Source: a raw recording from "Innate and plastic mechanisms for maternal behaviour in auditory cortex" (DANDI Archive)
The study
Pups away from the nest emit ultrasonic distress calls, and virgin females can learn to retrieve them while co-housed with a mother and litter. The authors imaged excitatory or inhibitory neurons in auditory cortex of female mice (mothers, pup-experienced virgins, naive virgins) while playing pure tones, recorded pup calls, or calls morphed in tempo.

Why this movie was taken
It is one recording of many, not chosen for what it shows, and may be uneventful. It shows the left auditory cortex in vivo of a lactating C57BL/6 mother, M001, during pure tones in half-octave steps. Sound times are not stored, so brightness changes cannot be matched to tones. One grey panel shows a calcium indicator (type not recorded) in excitatory neurons; a cell brightens as calcium rises with firing. Imaging was at about 3.9 frames per second; the clip is an excerpt (raw frames 514-747 of 1450) running from 0 to 59.14 s. A 3-frame running mean (0.8 s) and slight spatial smoothing blur fast events. Contrast is fixed; motion and bleaching are uncorrected. Scale is not recorded; the picture may be rotated or mirrored.

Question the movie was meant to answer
Which excitatory neurons in a mother's auditory cortex change their calcium signal while tones are played, and when?

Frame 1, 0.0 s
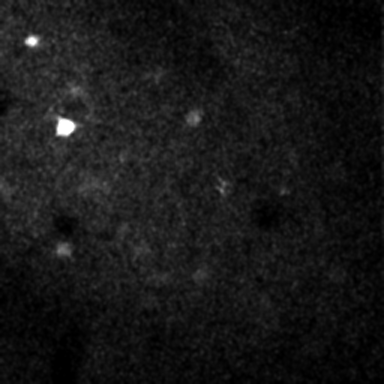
This is the auditory cortex of a lactating mother, where excitatory neurons receive sound-driven input from the auditory thalamus along with local excitation and inhibition. When one fires, voltage-gated channels admit calcium, which binds the indicator and brightens the cell; pumps and buffers then clear it. In other studies these neurons respond sparsely to tones, and neighbours often prefer different frequencies, so a tone series should recruit scattered cells rather than the whole field. The recording probes which cells respond, as a baseline for asking how motherhood shapes the processing of pup calls.

At the start, most of the population is quiet or too weakly labelled to resolve, lying within a faint haze that is probably neuropil, the mesh of fine dendrites and axons. One angular soma with short processes leaving its corners is intensely bright, as is a smaller profile nearby, while a few other cells glow faintly. The bright soma may be firing, but its signal fills the cell without a dark nucleus, so heavy indicator expression or high resting calcium is equally plausible; display saturation could also hide its changes. Dark patches are probably blood vessels, which exclude indicator. Only changes over time can separate activity from expression.

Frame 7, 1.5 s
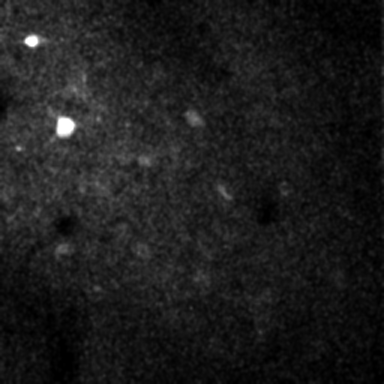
A broad calcium transient probably sweeps through the neuropil, the mesh of dendrites and axons, as a shared excitatory input reaches this patch of cortex. The haze climbs by about a fifth between 0.8 and 1.5 s, most strongly around the intense soma and the left-side cells, while the left vessel stays equally dark and the central soma keeps its brightness. A general change in illumination or focus would have altered those too, so real calcium entry, perhaps after a tone, explains the haze better.

A faint soma-sized patch between the intense soma and the right-hand vessel starts rising with the haze just after 1.0 s, and a small spot beside the intense soma appears at the same time. These are probably a neuron and a process recruited by the same input. The smaller bright profile also strengthens. Meanwhile the round central soma becomes oblong and the forked profile beside the right-hand vessel becomes a compact spot and then a streak, so a small depth shift, as breathing or body movement causes, probably accompanies the activity. Decay at a stable outline would confirm firing.

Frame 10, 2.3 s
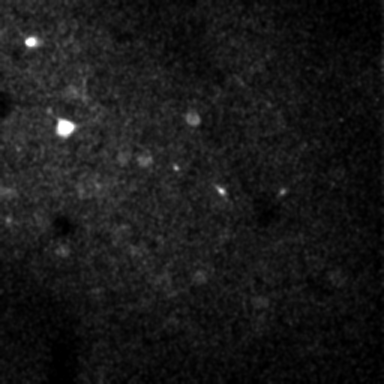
The broad neuropil transient is already subsiding, as expected when a brief shared input ends and pumps and buffers remove the calcium. The haze falls most of the way back by 2.3 s, about as quickly as it rose. The faint soma-sized patch behaves differently, brightening until about 1.8 s and then holding its signal in place while the haze falls. This makes it the first soma that probably fired, since a soma outlasting its surroundings is not simply carried by the haze. A fainter soma next to it also becomes clearer.

The spot beside the intense soma fades by 2.0 s, so a thin process may have cleared its load faster than the soma did.

A small depth shift continues alongside this. The central soma goes from oblong to round and the streak beside the right-hand vessel shortens into a compact bright spot, retracing part of its earlier sequence, while another spot appears between that streak and the intense soma. These are probably processes caught at different angles, and brightening with a change of outline is poor evidence for calcium entry.

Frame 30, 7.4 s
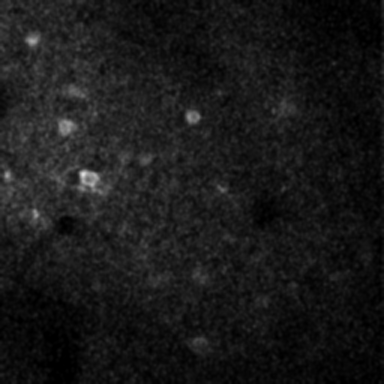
A scattered group of neurons probably begins firing together around 7.0–7.4 s, while a second, slower rise passes through the neuropil. The haze climbs from about 4.5 s and peaks near 6.9 s, and the faint soma-sized patch that loaded at 1.5 s, after clearing by 4.4 s, loads again and peaks near 5.9 s. Below the formerly intense soma, a cell barely above the haze at 6.7 s then lights up as a ring around a darker centre, the pattern expected when indicator fills the cytoplasm but not the nucleus. Short processes beside it brighten too. Neighbouring somata keep their outlines, so calcium entry explains this better than refocusing. Weaker signals appear near the left vessel and in a distant soma low in the field; shared tone-driven input or spontaneous network activity could recruit them.

Meanwhile, the intense soma fades from about 3 s, fastest before 5 s, while staying in place. It was therefore probably loaded with calcium from earlier firing, now being pumped out, which revises the suggestion that heavy expression might explain its brightness. The smaller bright profile fades in parallel, perhaps after shared activity. Bleaching is unlikely, since the central soma does not dim, though brief movement near 4.6 s adds to the fall.

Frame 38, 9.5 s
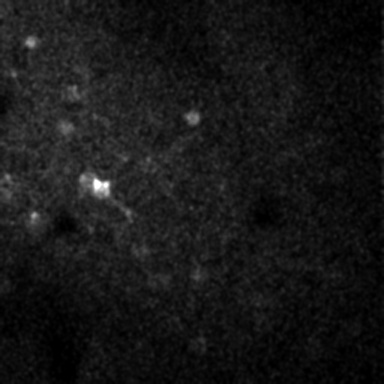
A second neuron, pressed against the ring-shaped cell, probably fires strongly just before 9.2 s, as the first cell's calcium signal falls. Its compact two-lobed body goes from barely visible at 8.7 s to the brightest structure in the field within about half a second, and a thin process leading away from both cells appears with it. That process is probably a dendrite carrying calcium from back-propagating spikes. The short processes seen beside the ring at 7.4 s may have belonged to this neighbour. However, the ring blurs into a broader patch and other profiles change outline around 8.7 s, so a depth shift may have brought the second cell into focus and exaggerated the rise.

The ring cell's decline from 7.7 s could mix calcium clearance with this shift. Two profiles to its left peak near 8.0–8.2 s, but they started rising within about half a second of the ring cell, which fits a shared input with different spike durations; a fine line runs from one of them toward the ring cell and may be its process. The two-lobed cell, nearly two seconds later, is the clear latecomer. The formerly intense soma keeps fading, while the central soma stays fairly steady.

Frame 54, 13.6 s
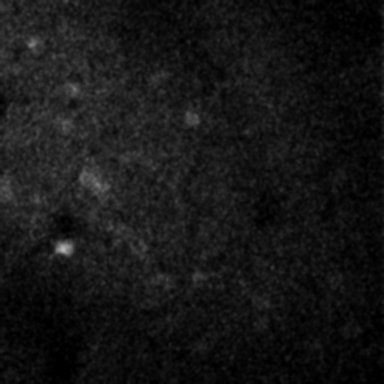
The two adjoining neurons now clear their calcium load. The two-lobed cell fades fastest between 9.5 and 10.8 s, and its thin process disappears with it. It keeps its paired lobes as it dims, so this rise and decay is clear evidence of real firing and makes refocusing a weaker explanation for its onset. The ring cell brightens again by 10.8 s as its neighbour falls, probably from a second spike burst, then both fade to near the haze by 13.6 s. Touching cells thus fire at different times, as differing inputs or tone preferences could produce.

The smaller bright profile from the start, beyond the left-side somata, rises again near 11 s, peaks near 11.5 s and decays, so its brightness too reflects activity rather than fixed expression. Just before 13.6 s, the soma below the left vessel lights up in place; it glowed faintly at the start and had faded by about 4 s, so this is probably a fresh burst in a cell that had fired earlier. The haze stays low throughout, so these events do not need a broad input. The central soma now dims too, weakening its earlier use as evidence against bleaching; calcium decline or focal drift could also explain this.

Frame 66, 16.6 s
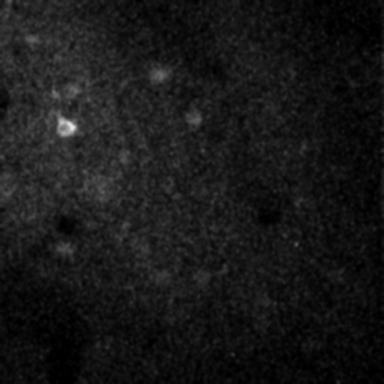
The formerly intense soma fires strongly again just before 16.6 s. After fading almost into the haze by 15.9 s, it becomes the brightest cell within about three quarters of a second, now as a triangular rim around a darker nucleus with a short process at one corner, probably the base of a dendrite. It occupies the same place as the soma that was intensely bright at the start, so that brightness came from earlier firing. Nearby somata stay in place and do not brighten comparably, so calcium entry explains this better than refocusing, although the old pair blurs at the same moment and some depth shift is likely.

Earlier, a soma above the central one brightens by 14.6 s, peaks near 15.1 s and then dims slowly. A curved process below it and a straight one nearer the left-side cells appear with it and vanish by about 15.6 s; they are probably dendrites sharing its calcium, though brief refocusing could also reveal them.

The soma below the left vessel fades in place, favouring a real calcium transient. These staggered single-cell events suit sparse recruitment, by tones or spontaneously.

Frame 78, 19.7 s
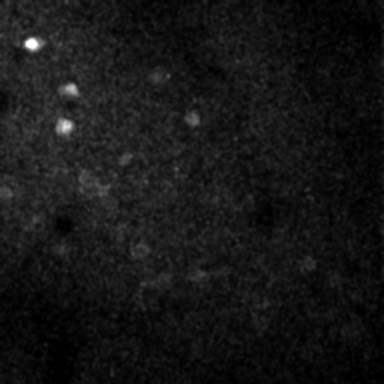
Three left-side neurons now load with calcium one after another, around a new rise of the neuropil haze that peaks near 17.2 s. A shared drive reaching cells with different inputs or thresholds, or separate spike bursts, could produce this order. The triangular cell keeps brightening until about 18 s, probably through further spikes. Its neighbour, faint at 17.7 s, lights up by 18.2 s and peaks near 18.5 s, with a thin process beside it that is probably a dendrite and fades by 19.2 s. The smaller bright profile farther along the group, hereafter the far-end cell, then starts rising by 18.7 s and is intensely bright at 19.2 s. By 19.7 s the first two are dimming in place, a rise and decay that supports real firing.

A ring-shaped cell below the right-hand vessel rises with the haze and peaks weakly near 17.7 s, so the input is not confined to the left-side group.

The triangular cell's dark nucleus fills in and stays filled as it dims, so saturation alone cannot explain this; a small depth shift or slow nuclear calcium could. The soma above the central one keeps fading, while the central soma persists.

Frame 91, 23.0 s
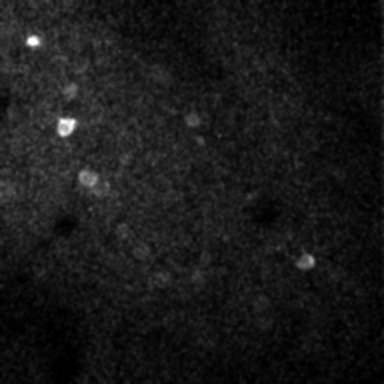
Three separated neurons now load with calcium within about a second, as the neuropil haze rises again after two seconds in which the left-side group was mostly clearing its earlier load. A cell below the right-hand vessel, probably the one that peaked weakly near 17.7 s, emerges between 22.0 and 22.5 s. A ring-shaped soma below the left-side group begins faintly at 22.5 s and strengthens by 23.0 s; it lies where the ring-shaped member of the earlier adjoining pair fired near 7.5 s, so it is probably that cell. The triangular cell, dimming until about 22.0 s, jumps sharply after 22.5 s, probably with a new spike burst. Its neighbour keeps fading, so the recruitment is selective. Shared input, perhaps a tone, fits the simultaneous haze and somata; temporal averaging limits how well they can be ordered.

The triangular cell's dark nucleus returns with this rise, as at its first onset. Depth shift may still explain the earlier filling, but slower calcium changes in a nucleus containing some indicator could too. The far-end cell stays intensely bright, so display saturation may hide its decay.

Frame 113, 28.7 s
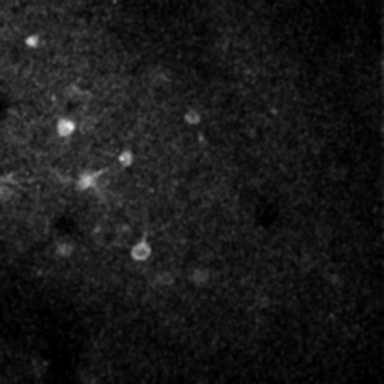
Three left-side neurons load with calcium between 27.6 and 28.7 s, in two steps and near a peak of the neuropil haze, after several seconds in which earlier loads were mostly clearing. The fading ring-shaped soma leads, nearly doubling its signal around 28.0 s as it turns star-shaped with branching processes. Calcium is probably filling its dendrites, though the central soma also sharpens, so a depth shift may contribute. About 0.8 s later a soma barely above the haze becomes a sharp ring around a dark nucleus with a thin process, probably a dendrite, and a smaller soma, faintly visible since about 24.8 s, jumps in brightness with it. Shared tone-driven or spontaneous input could link these cells.

The soma below the left vessel lights up again by 24.1 s and decays, showing that one cell can be recruited repeatedly. The triangular cell stays near saturation until about 26.2 s, then dims with its nucleus filled again. This repeated rim-then-filled sequence favours slow nuclear calcium over chance refocusing, although saturation hides the peak. The cell below the right-hand vessel fades from 23.0 s, and the far-end cell dims clearly by 27.6 s.

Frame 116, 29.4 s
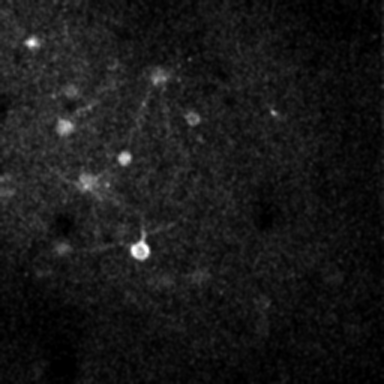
The ring-shaped neuron that lit up last keeps loading with calcium, probably through continued spiking. Its rim brightens steeply until about 29.2 s and then levels off near saturation, while its nucleus stays darker. The process leaving its top shows a side branch by 28.9 s, and another thin process extends from its opposite flank by 29.2 s. These are probably dendrites filling with calcium from back-propagating spikes, since they strengthen along with a soma that keeps its outline.

A second neuron, probably the soma above the central one that fired around 15 s, brightens from 28.9 s onward, with two thin processes emerging below it. Its earlier rise also came with processes, so repeated recruitment seems likely. However, another process appears near the triangular cell as that cell dims, so a depth shift probably exposes some dendrites.

The star-shaped cell fades and loses its strongest branch, consistent with calcium clearance plus refocusing. The smaller soma peaks near 29.2 s and then slightly dims.

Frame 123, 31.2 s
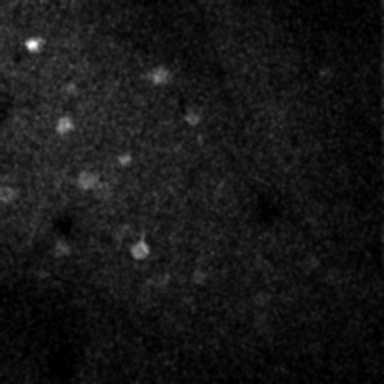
The neurons that had just loaded are now clearing calcium, with little sign of fresh firing. The ring-shaped cell starts dimming by 29.7 s and keeps fading. Its long side processes are mostly lost by 30.0 s, while the soma and the base of its top process remain visible. Thin dendrites can clear calcium faster because they have more membrane per volume, but a depth shift could also hide them. One probably occurs around 30.2–30.7 s, when the spot near the right-hand vessel vanishes, the central soma loses its ring and the star-shaped cell becomes a branchless patch.

The process near the triangular cell now appears to run toward the soma above the central one and fades with that soma's other processes by 30.7 s, so it may be its dendrite rather than an unrelated exposed one. The ring cell's nucleus also loses its contrast with the rim, consistent with slow nuclear calcium or refocusing. The cell at the far end of the left-side group stays bright, arguing against uniform dimming.

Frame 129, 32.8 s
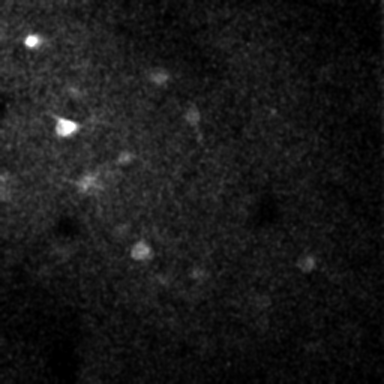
The triangular left-side neuron fires again, and the cells joining it are probably the same ones that were recruited with it at 23.0 s. The cell below the right-hand vessel starts first, emerging by 31.7 s as a ring around a dark nucleus, peaking near 32.3–32.5 s and then dimming slightly. The triangular cell jumps between 32.0 and 32.3 s and is near saturation by 32.5 s. The process at its corner strengthens with it, probably a dendrite loaded by back-propagating spikes. The neuropil haze rises at the same time, as it did near 23 s. The order resembles the earlier episode, so a shared input, perhaps a repeated tone, or a recurring local ensemble could drive both; two episodes without sound times cannot decide.

The third member, the star-shaped cell, is less certain. It regains its branches and brightens modestly by 32.8 s, just as the ring-shaped cell loses its top process and the small soma between them blurs, so a depth shift probably contributes. The far-end cell strengthens from about 31.3 s. The ring-shaped cell and the small soma show only a brief, slight rise between 31.5 and 32.5 s, from weak firing or focus, so strong recruitment remains selective.

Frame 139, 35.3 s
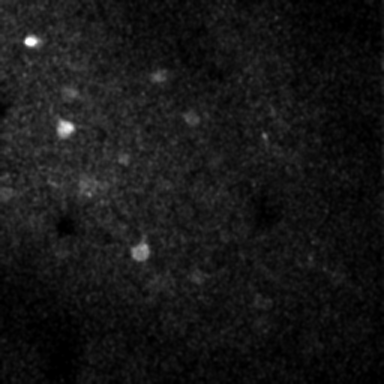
The triangular neuron and the cell below the right-hand vessel are now clearing their calcium, while the ring-shaped cell's decline turns into a modest new rise. The triangular cell loses its corner process by 33.3 s but dims only slowly, with near-saturated parts persisting until about 35 s. The cell below the vessel, already past its peak, drops to about a third of it by 35.3 s. Its load therefore looks like a short spike burst followed by pumping and buffering, whereas the triangular cell clears more slowly or adds a few spikes.

The ring-shaped cell bottoms out near 33.3 s, then brightens by over a third by 34.8 s, about when it regains its short top process. A small spike burst fits, but the process also comes and goes with focus, so refocusing may share in it.

The star-shaped cell fades too, but its branches give way to a diffuse patch by 34.6 s, so refocusing probably adds to any real decay. By 35.3 s the process below the central soma is lost and a small spot reappears near the right-hand vessel. The triangular cell's interior shows mottled, partly darker patches during this decline, so slow nuclear calcium is less certain. The far-end cell's brightest part stays saturated, hiding its kinetics.

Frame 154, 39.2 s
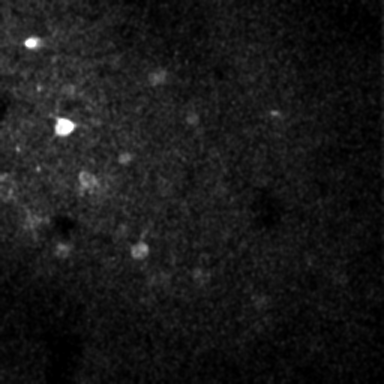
The ring-shaped neuron probably fires first in this interval, and the triangular neuron then leads a wider round of recruitment. The ring-shaped cell brightens by about half after 35.6 s, peaks near 36.4 s with its top process clear, and then fades again; the small soma rises more weakly with it. The triangular cell dims until about 37.6 s, starts rising by 37.9 s, jumps by 38.4 s and is near saturation by 39.2 s, when its corner process, probably a dendrite, returns. The soma below the left vessel leads slightly, emerging from 37.4 s and peaking near 38.1 s before dimming a little.

The cell below the right-hand vessel does not clearly join this time. That weakens the idea of a fixed ensemble and fits partly overlapping inputs better.

The star-shaped cell resolves from a diffuse patch into a ring by 38.4 s and brightens severalfold, a branched patch beside the left vessel lights up, the soma above the central one strengthens and the haze rises toward 39.2 s. Together these fit shared input, although new small spots suggest that a depth shift adds to it. The far-end cell dims by 37.4–38.7 s, then rebounds sharply from 38.9 s, probably through new spikes, so it is not continuously saturated.

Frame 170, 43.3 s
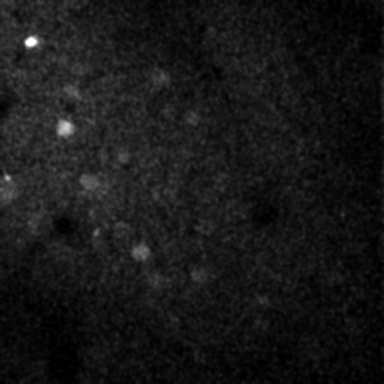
The triangular neuron holds a heavy calcium load and then clears it, while the star-shaped cell loads again. The triangular cell stays near saturation until about 41.7 s, longer than after its 32 s burst, so it probably kept spiking, although saturation hides the detail. Its corner process then disappears and its soma dims steadily through 43.3 s without moving, as pumping and buffering would produce. The far-end cell holds its load for as long. The soma below the left vessel fades sooner, mostly by 39.9 s, so these cells were probably driven for different lengths of time.

The star-shaped cell brightens by more than half between 39.9 and 41.2 s, sharpening into a ring, and a small spot at the edge of the left-side group rises within about half a second of it, peaks near 41.7 s and weakens by 43.3 s. The same edge profile and cell rose together near 7.3 s, so the spot may be a dendrite or axon sharing that cell's activity. Refocusing remains possible, since the cell also alternates with a diffuse patch.

Another spot nearer the triangular cell is brightest at 39.9 s and gone by 41.2 s. The ring-shaped cell and the small soma dip together at 39.7 s and recover by 40.5 s, which probably reflects depth.

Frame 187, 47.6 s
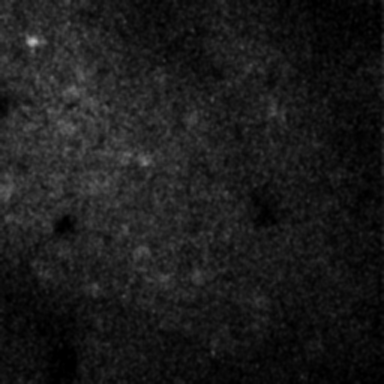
After several seconds of clearing, a broad calcium transient sweeps through the neuropil between about 47.1 and 47.6 s, probably driven by a strong shared input. Until then the triangular neuron dims gradually in place, as pumping and buffering would produce, and the far-end cell clears from about 46.3 s. The haze then climbs by about a fifth within half a second, most strongly on the left, while the left vessel stays equally dark. A soma beside a fainter one lights up with it, at the place of the soma-sized patch that loaded with the first haze rise at 1.5 s. The same tissue region and the same cell therefore respond alike about 46 s apart, as a repeated tone would produce.

The triangular cell's signal above its surroundings falls smoothly through this moment, so it disappears because it has nearly cleared and the haze has risen around it, not through a sudden loss of focus. The central soma does lose its outline at 46.4–46.9 s, before the haze rises, so some movement probably occurs as well.

Earlier, the central soma sharpens by 44.0 s, with a thin process, probably its dendrite, pointing toward the right-hand vessel. The process fades by 45.6 s while the soma persists, so a weak calcium rise or brief refocusing would fit.

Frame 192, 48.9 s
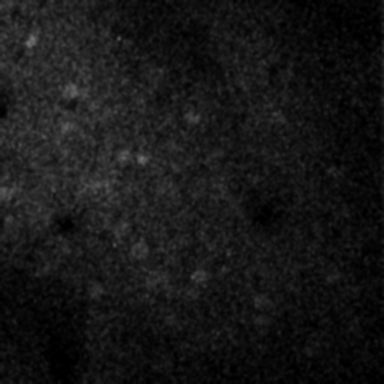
The broad neuropil transient peaks near 47.9 s and then clears, mostly within a second, the same brief course as the haze rise at 1.5 s. Pumps and buffers would produce this fall once the shared input ends. The soma that lit up with it also peaks near 47.9 s but dims more slowly, keeping more than half its signal at 48.9 s, while the fainter soma beside it becomes clearer. A soma outlasting the haze was also the pattern after 1.5 s, which supports real firing in the same cell on both occasions.

Thin oblique processes beside a left-side soma stand out around 47.9–48.1 s and are mostly lost by 48.6 s. They are probably dendrites carrying brief calcium with the haze, though they could also cross the plane only for a moment.

Somata between the two vessels regain compact or ring-like outlines as the haze falls, partly because a dimmer background reveals them and perhaps partly through refocusing. The far-end cell keeps dimming throughout. The triangular cell stays near the haze, so its earlier load has probably cleared rather than merely gone out of focus.

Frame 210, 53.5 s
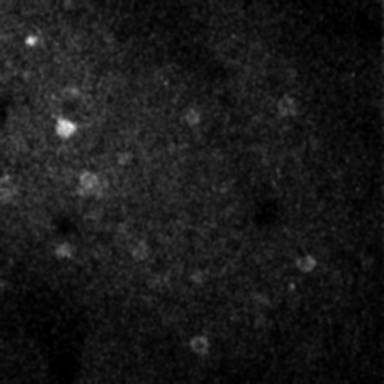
The triangular neuron fires strongly again, followed by scattered recruitment that recalls the group seen near 7 s. Before it, the small profile at the edge of the left-side group brightens from 49.4 s, peaks near 50.2 s and fades, without its usual companion, the star-shaped cell. The triangular cell, barely above the haze at 50.4 s, is bright by 51.2 s with a darker, mottled interior, peaks near 52.2 s, then dims slightly. Neighbours hold their outlines at its onset, favouring calcium entry over refocusing. Its interior fills in after the rim again, giving slow nuclear calcium some renewed support, though near-saturation and depth shift remain alternatives.

The far-end cell rises from about 51.8 s and peaks near 52.7 s, when the soma below the left vessel appears again and the star-shaped cell, above that vessel, resolves into a ring. Around 53.1 s the cell below the right-hand vessel and two distant ring-shaped somata rise together as the haze peaks. The one low in the field also lit up near 7 s, with the haze rise that followed the first broad transient. Its return about 46 s later, again one step after that transient, fits a repeated tone series better than a chance depth shift. The triangular cell had no such partner event, so not every cell follows the series.

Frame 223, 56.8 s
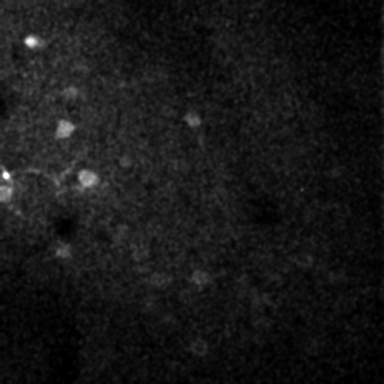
A new neuron at the tissue edge, beside the left vessel, loads with calcium first, followed by a second round of activity about two seconds later. The edge cell, faint at 53.5 s, becomes a bright rim around a dark nucleus by 54.0 s, peaks near 54.5 s, then dims in place, as a short spike burst would produce. The soma below the left vessel brightens alongside it, briefly showing a process, then fades, and the soma above that vessel shows a smaller peak at the same time.

The far-end cell dims until about 55.3–55.8 s, then jumps by 56.3 s, probably firing again. The small profile near the edge cell becomes intense from 56.1 s, and the soma above the left vessel brightens mainly by 56.8 s with thin, curved branches between them. These two also rose together near 7.3 and 41 s, so the branches are probably dendrites or an axon sharing that soma's activity, though refocusing may help expose them.

The central soma strengthens until about 55.6 s with a thin process below it, as it did near 44 s, supporting that this is its own dendrite. The triangular cell and the one below the right-hand vessel mostly clear calcium.

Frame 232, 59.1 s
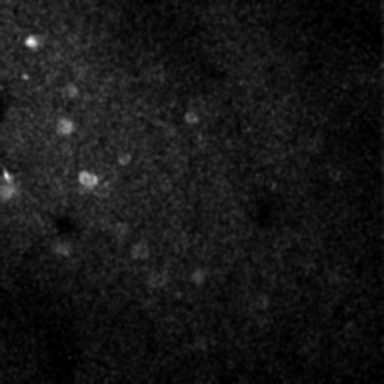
The soma above the left vessel finishes a spike-driven calcium rise and then starts to clear it, as a short burst would produce. It brightens through 57.3–57.6 s and dims from 57.9 s in nearly the same place. It sits where the ring-shaped cell fired near 7.5 s and where the star-shaped cell lay, so these are probably one neuron. Its interior is fairly filled at 56.8 s but darker than the rim during the decline, opposite to the triangular cell's sequence, so slow nuclear calcium cannot be a general rule here and focal depth probably matters.

The curved branches beside it fade mostly by 57.6–57.9 s, while it is still bright. Faster dendritic clearance could explain this, but nearby outlines change by 57.3 s, when a new small spot also appears, so refocusing probably contributes. The intense profile near the edge cell holds its signal until about 58.6 s. The far-end cell strengthens until about 57.6 s, then dims slightly; the triangular cell and the central soma fade gradually.

The clip ends with mostly clearing cells, after selective, staggered and sometimes repeated recruitment. The neuropil's rises recur about 46 s apart, which suggests a repeated sound sequence, although the sound times themselves are unknown.

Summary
Auditory cortex excitatory neurons integrate thalamic and local input. Firing admits calcium, which buffers and pumps then lower. Here a small, scattered set of cells loaded with calcium at different times, against brief rises of the whole neuropil haze.

The haze rose most near 1.5 and 47.9 s, and less near 6.9, 17.2, 23, 28, 33, 39, 43 and 53 s. The two largest rises recruited the same soma between the left-side group and the right-hand vessel, while the left vessel stayed dark, so they are probably synaptic activity rather than focus changes.

The intense soma at 0 s is the triangular neuron, which fired again near 16.5, 23, 32, 38 and 51 s. The smaller bright profile is the far-end cell. The ring cell at 7.5 s, the star-shaped cell and the soma above the left vessel share one position and are probably one neuron; the two-lobed cell beside it fired clearly only at 9.2 s. Other cells joined near 13.5 s (below the left vessel), 29 s (ring cell with dendrites) and 54 s (edge cell).

Small depth shifts recur and alter outlines.

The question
The movie answers it partly: it shows which neurons changed, and gives indirect evidence that sound drove some of it. The first 13 s of the haze trace matches the last 13 s at a lag of about 46.1 s (correlation 0.9), and its peaks fit steps of about 5.1 s, nine per cycle. Nine half-octave tones would span four octaves, so a repeating tone series is plausible. In another mouse hearing pup calls, the haze also recurs, about every 10.2 s; in a third no period stands out. The patch soma (1.5, 48 s), the low distant soma (7, 53 s) and the cell above the left vessel (7.5, 54 s) follow the repeat. The triangular cell and the soma below the left vessel (13.5, 24, 38, 54 s) do not, so they may follow other inputs. Which tone drove which cell stays unknown, and nothing here tests an effect of motherhood.

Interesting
1. The neuropil repeats more reliably than single neurons. Shared input may be stable from one presentation to the next while spiking varies. Confidence is moderate for the repeat, which rests on one overlap, and low for the cause. Test with sound times and more cycles.

2. The triangular cell fires repeatedly with changing partners: the cell below the right-hand vessel rises near it at 17, 23 and 32 s, not at 38 s, and two seconds after it at 53 s. They may share some inputs. Confidence is moderate for recurrence, low for coupling. Test with silent trials and shuffled correlations.

3. The ring cell lit at 29 s stays visible beyond 43 s, but rises again near 36 and 40 s. Renewed spiking therefore explains part of its persistence, though focus may explain the 40 s rise. Thin processes appear with firing somata and often vanish first: near 15 and 29 s for the soma above the central one, near 44 and 56 s for the central one. They are probably dendrites loaded by back-propagating spikes. Confidence is moderate. Test with a structural label and faster volumetric imaging.

